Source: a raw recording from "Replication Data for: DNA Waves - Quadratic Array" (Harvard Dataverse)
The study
Cell-free polymer biophysics. Solutions of purified, fluorescently stained DNA are driven by pressure through a square array of fixed micropillars. DNA length (1 to about 166 kbp), concentration, buffer and pressure vary between recordings, to see how the solution behaves under different conditions.

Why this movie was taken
It is one of a pressure series (50 to 1000 mbar) with phage lambda DNA (48.5 kbp), 400 ng/µL, in 5x TE with beta-mercaptoethanol (inferred 3%). This one is nominally 1000 mbar; when pressure was switched on or off is unknown. Single-panel widefield fluorescence, 10x, mid-array (inferred from file name). Grey is DNA-bound dye (YOYO-1); brightness roughly follows local DNA amount and illumination. Pillars (about 18 µm pitch) and walls are dark; there are no cells. About 1.60 µm/pixel (inferred). 225 consecutive raw frames, 21.0 ms apart, exposure 19 ms, 4.50 to 9.22 s of a 60 s recording. Fixed contrast for this movie, gamma 0.8, so brightness cannot be compared between movies. Single molecules are not resolved. Flow direction along the channel is not recorded, and fluid can pass several pillars between frames. The excerpt was not chosen for its content and may be uneventful.

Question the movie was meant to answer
At this pressure, how is DNA fluorescence distributed across the pillar array, and does the distribution change over time?

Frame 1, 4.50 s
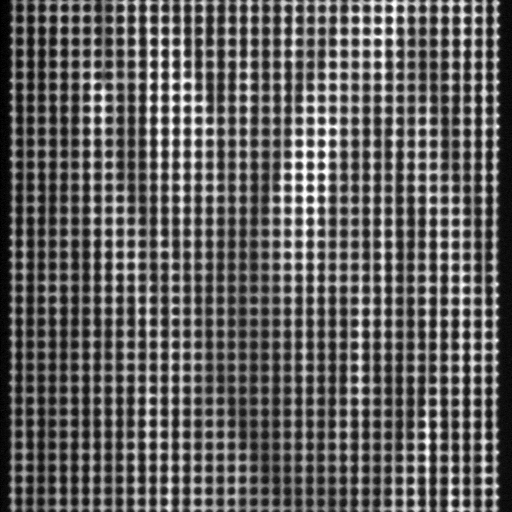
This is a solution of purified phage lambda DNA, pushed by pressure between fixed pillars. Each 48.5 kbp molecule is a flexible coil about a micrometre across at rest, but its contour is roughly 16 µm or more, close to the pillar pitch. At 400 ng/µL, coils of this length should overlap strongly, so neighbours hinder one another's motion. In other work, flow through such arrays stretches crowded DNA repeatedly; because it recoils slowly, the solution stores elastic stress, which can make flow unstable even without inertia. The recording asks whether, at nominally 1000 mbar, DNA stays evenly spread or forms a changing pattern.

DNA is already unevenly distributed. YOYO-1 marks a dense patch about four or five pillars wide and over ten rows long, beside a depleted band that continues along the channel. Within the patch, DNA fills the gaps all around the pillars; in several dimmer regions it is concentrated in lanes along the channel, with less between successive pillars. Smooth uneven illumination would not give such abrupt local edges. The elongated patches and streaks suggest the solution is flowing and probably elastically unstable, but one frame cannot show movement, its direction or whether the pattern lasts.

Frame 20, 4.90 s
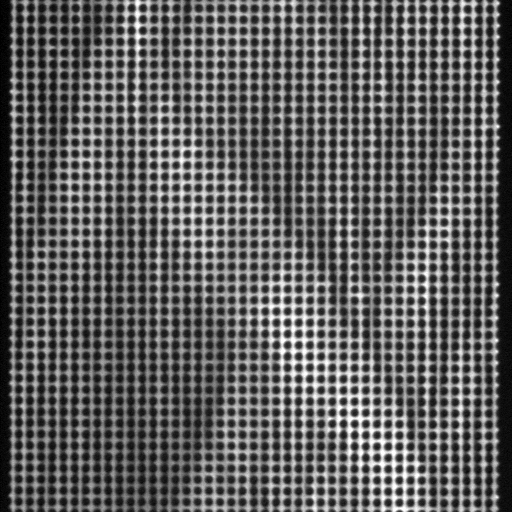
The DNA solution carries a travelling pattern of dense and depleted zones, and it reorganises as it moves. The dense patch slid along the channel and left the view in about 0.3 s, covering roughly a dozen pillar rows in the first 0.2 s, or about 1 mm/s. The slanted dense edge that already bordered the depleted band at 4.50 s advanced the same way, strengthening into a broad band as its upstream part entered view. Its leading edge meets an oppositely slanted one in a V that opens toward the direction of travel, enclosing depleted DNA; another depleted zone follows behind.

This confirms an unsteady pattern and weakens any explanation by fixed illumination. Pure carriage seems insufficient, because the bands change shape and one DNA-rich lane kept its column for about 0.3 s before fading as the V passed. Probably, stretched, overlapping coils locally alter elastic stress and flow resistance, steering neighbouring fluid and coupling many pillars into oblique waves. The pattern's speed need not equal the fluid's, and molecular stretching is not visible here.

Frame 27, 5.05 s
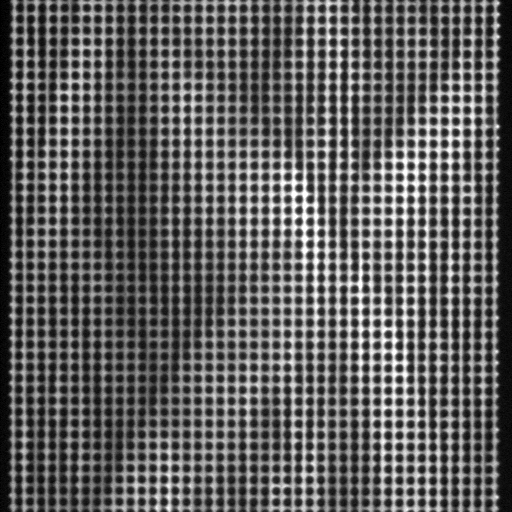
The dense and depleted DNA zones keep travelling as a coupled wave, but the wave changes shape as it goes. Both arms of the V advanced about eight or nine pillar rows in 0.15 s, roughly 1 mm/s, matching the earlier pattern speed. Meanwhile the longer arm lost its upstream-to-downstream evenness: its far end faded and its dense core narrowed into a steeper streak, while the opposite arm broadened and became richer in DNA. The depleted zone behind stretched into a long strip, and a lane that was DNA-rich at 4.90 s became depleted. Another dense patch is entering behind it.

Diffusion cannot do this: even a dilute lambda coil would move less than a micrometre in 0.15 s, so flow must be redistributing the DNA across many pillars. Probably the elastic stress of stretched coils shifts flow between lanes, letting one arm grow as the other thins. DNA-rich lanes inside the V suggest sideways steering, though fluid velocity is not measured.

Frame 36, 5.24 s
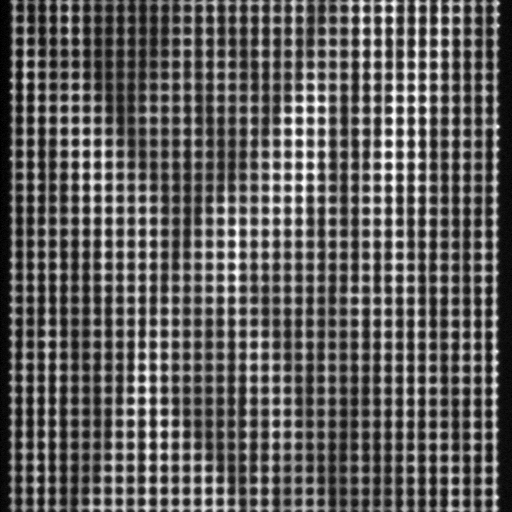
The DNA wave repeats, but at a new place across the channel. The earlier V was carried out of view by about 5.13 s, its dense streak breaking up into lanes. The long depleted strip behind it shortened from its upstream end and became enclosed in a new V, whose tip lies roughly 15 pillars to the side of the old one. The oblique arm already there stayed DNA-rich, while the opposite arm strengthened mainly after 5.13 s. The new tip advanced about seven rows in the last 0.1 s, again roughly 1 mm/s.

So the speed and V shape recur while the position and relative strength of the arms do not, which fits a self-organised wave better than a single defect in the array seeding it. Probably, stretched coils hold elastic stress over several pillars, so each dense band deflects the fluid following it and helps set where the next one forms. Another depleted zone behind a slanted dense edge is entering upstream, so the pattern is continuing.

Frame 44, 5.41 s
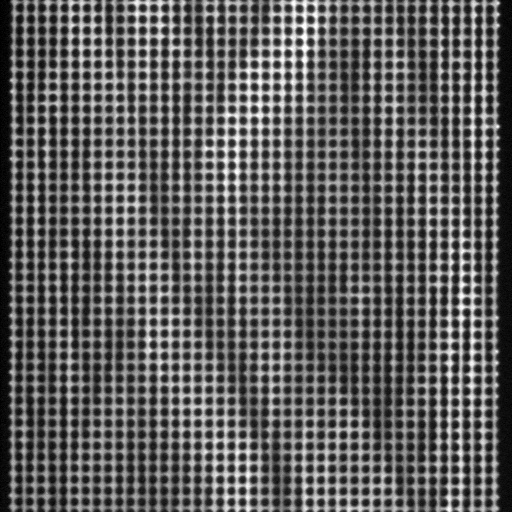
The DNA wave is again remaking its arms while it travels, and the depleted zone has shifted toward one side wall. The right-hand arm, which slants like the previous V's edge, stayed DNA-rich and advanced about seven or eight pillar rows in 0.17 s, roughly 0.8 mm/s, near the earlier pattern speed. The opposite arm broke into thin lanes by about 5.34 s, and the depleted pocket between them narrowed as it was carried out of view. A depleted lane kept its column for about 0.1 s as the arms passed.

Behind it, the second depleted zone lengthened into ground that had been DNA-rich. From about 5.30 s, DNA-rich lanes strengthened beside the wall, so the depletion now tapers to a tip some 18 pillars sideways from the old one. This blunter V supports a recurring wave without a fixed seed. Probably, fluid is steered into lanes between zones of stretched, stress-bearing coils, though changing DNA supply from upstream could also contribute.

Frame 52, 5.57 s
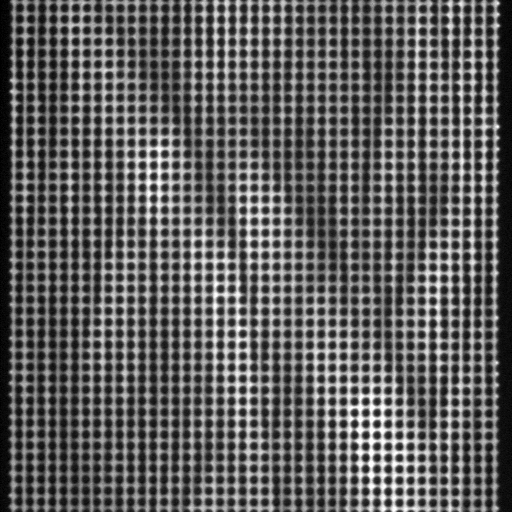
The DNA wave keeps its V shape but adds substructure: a second dense band builds up alongside the first, across a thin depleted streak left between them. The old right-hand arm thinned into lanes and was mostly gone by about 5.51 s. The V's depleted tip advanced about eight rows in 0.16 s, roughly 0.9 mm/s, this time in nearly the same columns. Its wall-side arm shifted inward by about three pillars. Of two dense knots on the paired bands, the outer climbed about eight rows in the last 0.1 s, closer to 1.4 mm/s, so parts of the pattern move at different rates. Behind the tip, a compact DNA-rich patch entered and intensified.

Steering a uniform, incompressible solution cannot by itself concentrate DNA, which qualifies my earlier flow-redistribution explanation. From the most depleted to the densest zones, the dye signal rises about 2.5-fold in the gaps between successive pillars but only about 1.8-fold in the open lanes, so dense zones hold much of their extra DNA in those gaps. In related square arrays, vortices there repeatedly accumulate and shed DNA (PMC10893274), which probably happens here too, although vortices are not resolved. Inherited upstream unevenness or redistribution through depth could also contribute.

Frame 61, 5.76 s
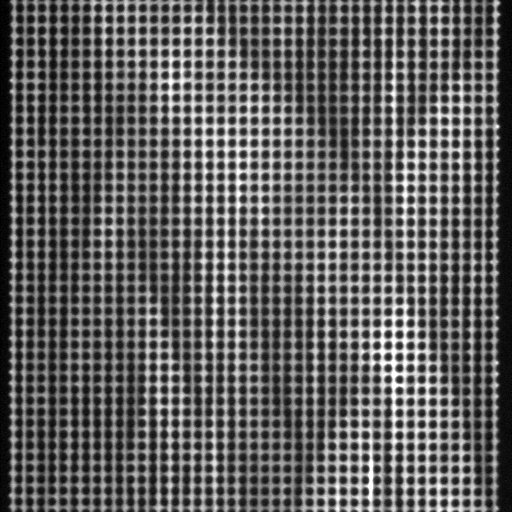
The DNA wave keeps its V but loses the substructure seen at 5.57 s: the two parallel dense bands fuse into one broad, more even arm. The inner knot advanced about seven or eight pillar rows by 5.68 s (roughly 1.3 mm/s) while spreading into lanes, whereas the outer knot moved about nine rows in 0.19 s (roughly 0.9 mm/s). The depleted streak between them filled from its upstream end and was nearly gone by 5.70 s. Diffusion is far too slow to fill gaps this wide, so unequal, sideways-steered flow probably interleaved the bands; DNA overlapping at different depths could also mask the streak.

The V's tip still advanced at about 1 mm/s, and the compact patch behind it at about 0.7 mm/s. From about 5.68 s, another depleted pocket emerged toward the opposite wall, with a DNA-rich streak strengthening behind it. Fine structure is thus short-lived, while the larger alternation persists, consistent with elastic stress coordinating flow over many pillars, though stress itself is not visible.

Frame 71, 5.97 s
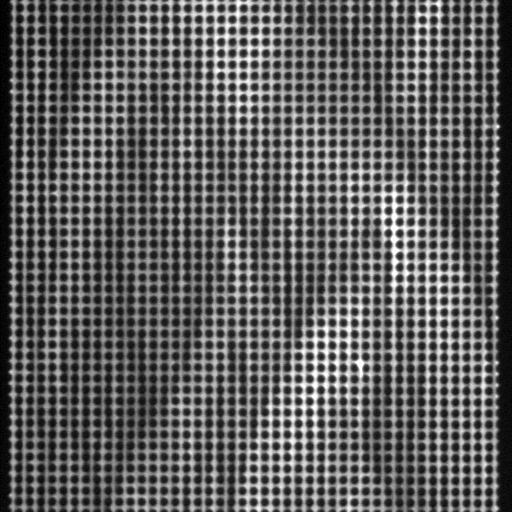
The dense DNA behind the old V spreads into a new oblique front, probably while the solution moves through it faster than the front travels. The compact patch's leading tip advanced about ten pillar rows in 0.21 s, roughly 0.9 mm/s, and narrowed into a few lanes. The DNA-rich band trailing from it toward mid-channel broadened and intensified, while a depleted zone opened between its two arms. The streak toward the opposite wall faded into lanes, and a broad depleted zone followed.

A bright speck, perhaps a DNA tangle or other aggregate, gives a rare hint of material motion. It was drawn into a streak at 5.76 s, then covered about eight rows by 5.81 s, if it is the same object, or roughly 3.5 mm/s; the streak length agrees. It then crept only about two rows by 5.97 s, probably snagged on pillars, while the pattern passed. If it first moved with the fluid, the dense zones are partly a wave that DNA enters and leaves, perhaps where stressed coils locally raise resistance.

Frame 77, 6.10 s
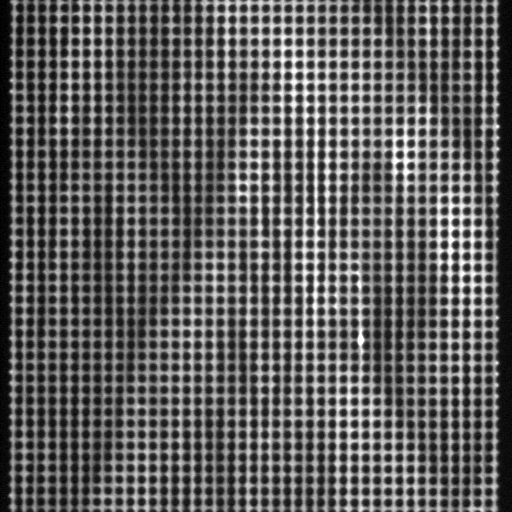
The oblique front of dense DNA breaks into lanes that run into the depleted strip ahead of it, while the wider wave continues. From about 5.99 s, thin DNA-rich lanes filled that strip over many rows, each within roughly 60 ms, and lanes nearer the dense core filled about 50 ms after the first, while the core itself thinned. The outer knot advanced only about five rows in 0.13 s (roughly 0.7 mm/s), so lane filling outpaces the pattern; DNA is probably carried quickly along low-resistance lanes, and the staggered filling suggests that each lane's change helps trigger its neighbour's, although lateral or through-depth supply could contribute. A second depleted pocket advanced beside the lanes, and the wall-side DNA intensified.

The speck, a probable aggregate, crept about two rows, mostly after 6.04 s. From about then a thread reached some seven rows ahead of it; its forward part stayed beside the same pillars while the aggregate closed the distance to five or six rows by 6.10 s. At around 100 µm, that is far longer than one lambda molecule, so it is probably a many-molecule strand drawn ahead by drag and hooked on a pillar. This supports snagging and flow in the pattern's direction, without measuring fluid speed.

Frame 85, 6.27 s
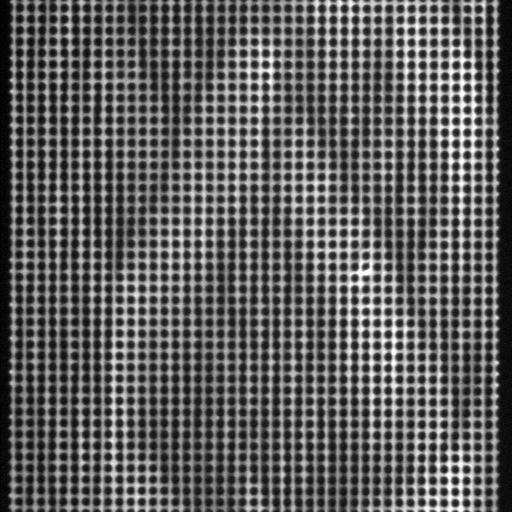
The DNA lanes that filled the depleted strip at 6.04 s were a brief bridge. By 6.16 s they had thinned, and a new depletion opened between the outer knot and the core, then joined the older pocket to form one long oblique strip. The dense DNA now forms a zigzag: a wedge pointing in the direction of travel between two depleted Vs. Probably, DNA supply was steered away from those lanes, though simple carriage also contributes. The outer knot, now the wedge's tip, advanced about ten or eleven pillar rows in 0.17 s (1.1 mm/s), as did the wall-side patch, so the knot's slower advance before 6.10 s did not last.

The aggregate again moved in a jump: over three rows between 6.12 and 6.16 s (roughly 1.5 mm/s), then under two by 6.27 s. Its forward thread disappeared and it came to lie obliquely between pillars, probably snagged, as the dense arm moved past. That fits slower flow inside dense DNA, but snagging alone could explain it. Another dense patch is entering near the wall, continuing the wave.

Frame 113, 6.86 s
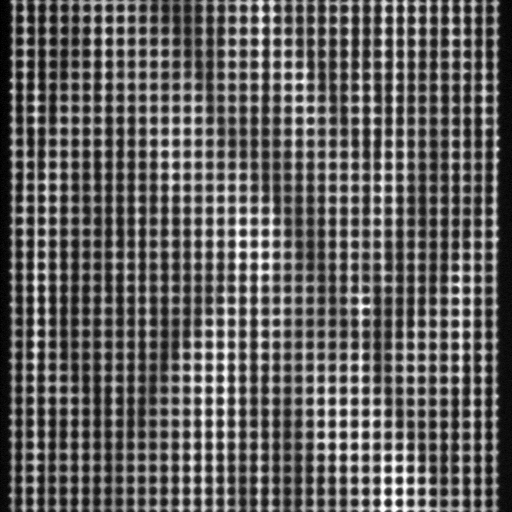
The DNA wave now builds closed cells: by 6.46 s, two Vs facing opposite ways enclosed a depleted zone nearly 30 pillars wide, most of the channel. The cell's front was carried out of view, and its trailing V advanced five or six rows in about 0.1 s (roughly 0.9 mm/s), the usual pattern speed. DNA-rich lanes inside it thickened into a central arm by 6.67 s, dividing the V into two depleted pockets. Behind it, dense DNA gathered mid-channel and then forked around a new depleted streak, while the wall-side arm broke into lanes by 6.86 s. Probably, stress from stretched coils links neighbouring lanes, so oblique bands meet, split and form again.

The aggregate stayed nearly still until about 6.31 s, sped up to cover four rows by 6.45 s, then eight more by 6.54 s (roughly 1.7 mm/s), and slowed again beside the same dense arm. This favours snagging and release over slower flow inside dense DNA, suggested earlier. A second speck near the right-hand wall was drawn into a streak and covered about 16 rows between 6.50 and 6.56 s, or 4 to 5 mm/s, before stalling for over 0.1 s. If specks move with the fluid when free, fluid in open lanes runs several times faster than the pattern. By 6.86 s another speck lay in nearly the first one's lane, so clumping is probably not unique to one strand.

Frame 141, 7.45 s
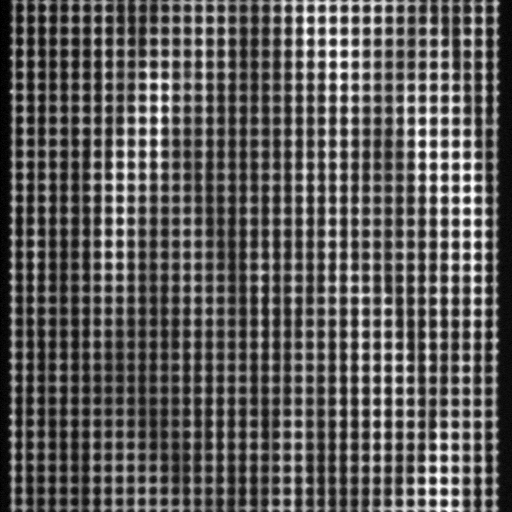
The DNA wave joins its bands across the channel, then pulls them apart again. By 7.05 s two dense patches had merged into one oblique band about 27 pillars wide and 40 rows long, reaching the right-hand wall. The opposite arm of the earlier fork faded meanwhile. By 7.26 s a new, longer arm had strengthened on that side, so the band became a wedge pointing in the direction of travel. A dense patch that entered inside the wedge advanced about 20 rows in 0.29 s (1.2 mm/s), then thinned into lanes. By 7.45 s the densest DNA lay in short arms nearer both walls and in a compact mid-channel patch, left from the wedge and now leaving view; the middle behind it was patchier and partly depleted, and another dense patch was entering.

Growth and loss of arms at a nearly constant pattern speed again argue against simple carriage of fixed clumps. Probably, relaxing and restretching of overlapping coils shifts resistance between lanes, letting one oblique front replace another, although uneven DNA arriving from upstream could contribute. The pattern shows no sign of settling.

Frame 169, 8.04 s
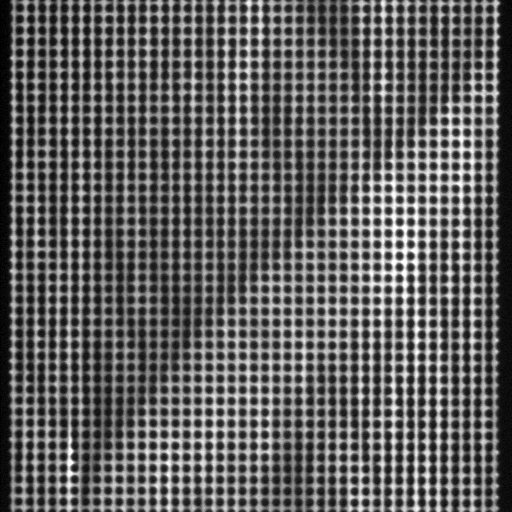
The DNA wave trades several small Vs for one long oblique front, passing through a weak, more even state between them. Around 7.64 s, dense knots bordered short Vs across mid-channel. These were carried on and thinned into lanes, and by about 7.77 s large-scale unevenness had fallen by roughly a quarter from 7.45 s, the lowest so far. Meanwhile the dense patch near the right-hand wall spread inward behind them, and contrast rose again. By 8.04 s its edge runs from that wall almost to the opposite one, crossing more than 35 pillars, though part of this length simply entered view. The patch's core advanced about 19 rows in 0.48 s (0.7 mm/s). The front at mid-channel gained about seven rows after 7.93 s, closer to 1.1 mm/s, so the front is reshaping as well as travelling.

DNA fills the gaps all around the pillars behind the edge, but is depleted and confined to lanes just ahead. Probably, sideways-linked elastic stress lets neighbouring lanes switch in sequence, keeping the edge sharp over such a distance. A new depleted pocket already interrupts the dense zone behind, so the long front need not be stable.

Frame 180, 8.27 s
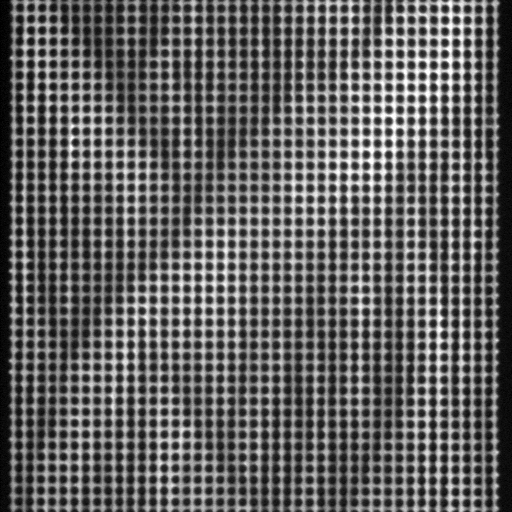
The long oblique front of dense DNA keeps its slope as it advances about 11 rows in 0.23 s (roughly 0.9 mm/s), but it no longer stands alone. From about 8.12 s an opposite arm strengthened on the left-hand side, and by 8.19 s the two enclosed a depleted V, with a thin depleted strip still trailing past its tip. Behind the front, depleted lanes spread from mid-channel toward the right-hand wall, so the dense zone is being hollowed into a band. Probably, stress in stretched coils diverts flow around the front and helps set up the opposing arm, though carriage from upstream contributes.

A bright aggregate just ahead of the front gives the strongest hint yet that fluid outruns the wave. If it is the same object, it covered about 20 rows in its lane by 8.08 s, near 9 mm/s, then about four by 8.12 s, and afterwards crept while the new arm filled in around it. Rising local resistance or snagging on a pillar could explain the slowing.

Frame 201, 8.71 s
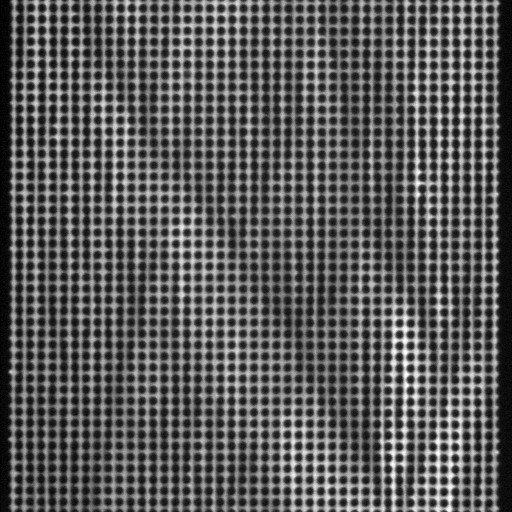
The DNA wave reverses the slant of its main front, passing through a weaker, more even state on the way. The old front kept advancing at roughly 1.1 mm/s until 8.42 s while its densest DNA shifted from the right-hand wall toward the left. By 8.50 s it had spread into lanes, and large-scale unevenness kept falling, to about 70% of its 8.29 s value by 8.67 to 8.71 s. The depleted zone hollowed out behind it had meanwhile gained an oppositely slanted edge. That edge advanced only about eight rows between 8.50 and 8.71 s (roughly 0.7 mm/s, slower than usual and slowest at first) and lengthened into a band running from the left side down to a new dense patch. Near the right-hand wall, DNA-rich columns strengthened after 8.63 s, rebuilding an opposing arm.

Probably, stretched coils relaxed as the old front broke up, while elastic stress and diverted flow favoured the other slant; uneven upstream supply could also contribute. The pattern never became uniform: the new slant was already organised while contrast was lowest, so this looks like one front replacing another rather than settling.

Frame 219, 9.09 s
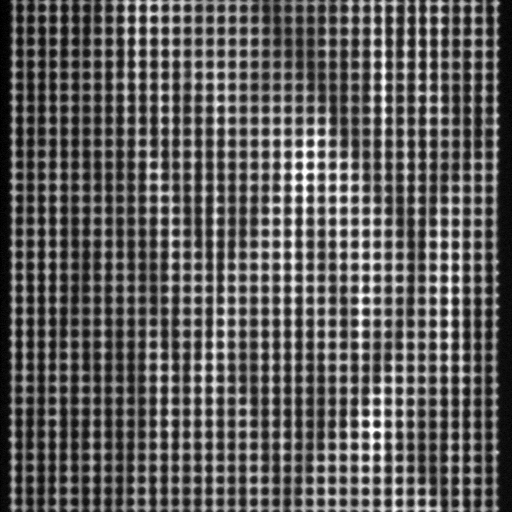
The DNA wave turns its long oblique front into a wedge pointing in the direction of travel. Until 8.84 s the band held its slant and grew denser toward its trailing end, while the knot near the right-hand wall spread into lanes. A compact core then strengthened at mid-channel and advanced about 11 pillar rows from 8.90 to 9.09 s (roughly 1 mm/s), shifting sideways by about two columns. A depleted pocket opened behind the band. Dense DNA entering from upstream closed its rear, and an opposite arm connected this DNA toward the core.

Between 9.03 and 9.09 s, much of that pocket filled with DNA-rich lanes, another brief bridge like the one near 6.04 s. Diffusion is far too slow for this, so DNA was probably steered in along lanes as stressed, overlapping coils changed local resistance; flow through depth or uneven supply could contribute. A further dense patch follows at the same speed, so the distribution remains uneven and time-dependent, with recurring motifs but no steady or exactly repeating pattern.

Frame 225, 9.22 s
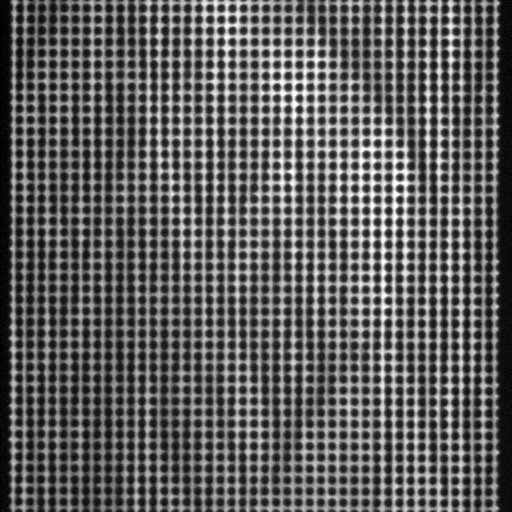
The DNA wave shifts its densest part from the wedge's old core to its right-hand arm, rather than simply carrying the core along. The core advanced about six or seven pillar rows in 0.13 s (roughly 0.9 mm/s) and weakened. The patch behind followed at a similar speed, about three or four rows by 9.16 s, then thinned into lanes joining that arm. By 9.22 s the arm was broad and DNA-rich, with a sharp oblique edge against the depleted strip near the right-hand wall.

Probably, flow along the lanes fed DNA into the arm, while stress in stretched, overlapping coils held the edge across neighbouring lanes; through-depth redistribution could also contribute. The left arm faded and the upstream half of the field became clearly more even, but the weak states near 7.77 and 8.71 s were each followed by a new front, so this need not be settling. Over these 4.7 s, DNA stayed in travelling, continually reshaped bands.

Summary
Purified lambda DNA, a flexible polymer crowded enough for neighbouring coils to overlap, was driven between fixed pillars. Its dye signal formed dense and depleted zones that travelled along the channel at roughly 1 mm/s, reshaping as they went. A dense patch at 4.50 s left view within about 0.3 s. V-shaped bands then recurred at different places across the channel (4.90 to 5.57 s). Lanes briefly bridged a depleted strip near 6.04 s, and opposing Vs enclosed a wide depleted cell by 6.46 s. The pattern was weakest near 7.77 s, before one oblique front spanned most of the channel at 8.04 s. It weakened again by 8.71 s as an oppositely slanted band replaced that front. At 9.22 s the densest DNA lay in one arm, with much of the upstream field more even.

Diffusion is far too slow for these changes. The signal varies more in the gaps between successive pillars than in the open lanes, so the wave probably fills and empties DNA held there; vortices in such gaps accumulate and shed DNA in related square arrays (PMC10893274). Probably, elastic stress of stretched coils links neighbouring lanes and redirects flow. Neither stress, stretching, vortices nor fluid velocity was measured.

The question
The movie answers clearly that DNA fluorescence is uneven and time-dependent at this nominal pressure. Dense, often oblique bands fill the gaps around pillars, while in many depleted zones DNA is confined to lanes along the channel. Frames at 4.50, 5.41, 6.10, 8.04 and 9.22 s show different arrangements; the consecutive frames between establish travel and reshaping. Motifs recur without an exact repeat, and 4.7 s shows no lasting steady state. The cause is answered only partly: elastic instability fits, but uneven upstream supply and depth effects remain possible. Large-scale fluctuation is about 15% of the local mean here, against roughly 5% and 2% in single companion recordings at 400 and 150 mbar. This suggests stronger waves at higher pressure, but there is one excerpt per pressure, each with its own display contrast, and the pressure history is unknown.

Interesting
1. Fluid probably outruns the pattern. Probable aggregates moved at about 3 mm/s (5.76 s), 4 to 5 mm/s (6.53 s) and 9 mm/s (8.08 s), but also crept, so DNA may pass through dense zones. Confidence: moderate, because aggregates snag and frame-to-frame identity is inferred. Test: track small passive beads with faster imaging alongside the DNA signal.

2. A probable aggregate had a thread about 100 µm long from 6.04 to 6.10 s, far beyond one lambda contour. Its forward part stayed beside the same pillars while the aggregate closed in, as if hooked there. Drag may pull strands from many entangled molecules, or dye, protein or debris may bind them together. Confidence: moderate that it exceeds one molecule, low on composition. Test: filter the DNA, vary dye and reductant, add DNase, and image at higher magnification.

3. The long front formed after one weak state (7.77 s) and was replaced by the opposite slant through another (8.71 s), when the new edge first moved at only about 0.7 mm/s. The two slants may be competing states of a sideways-coupled elastic wave. Confidence: high for the change, low for its cause. Test: record longer, image the inlet simultaneously, and vary DNA relaxation time and pillar geometry.

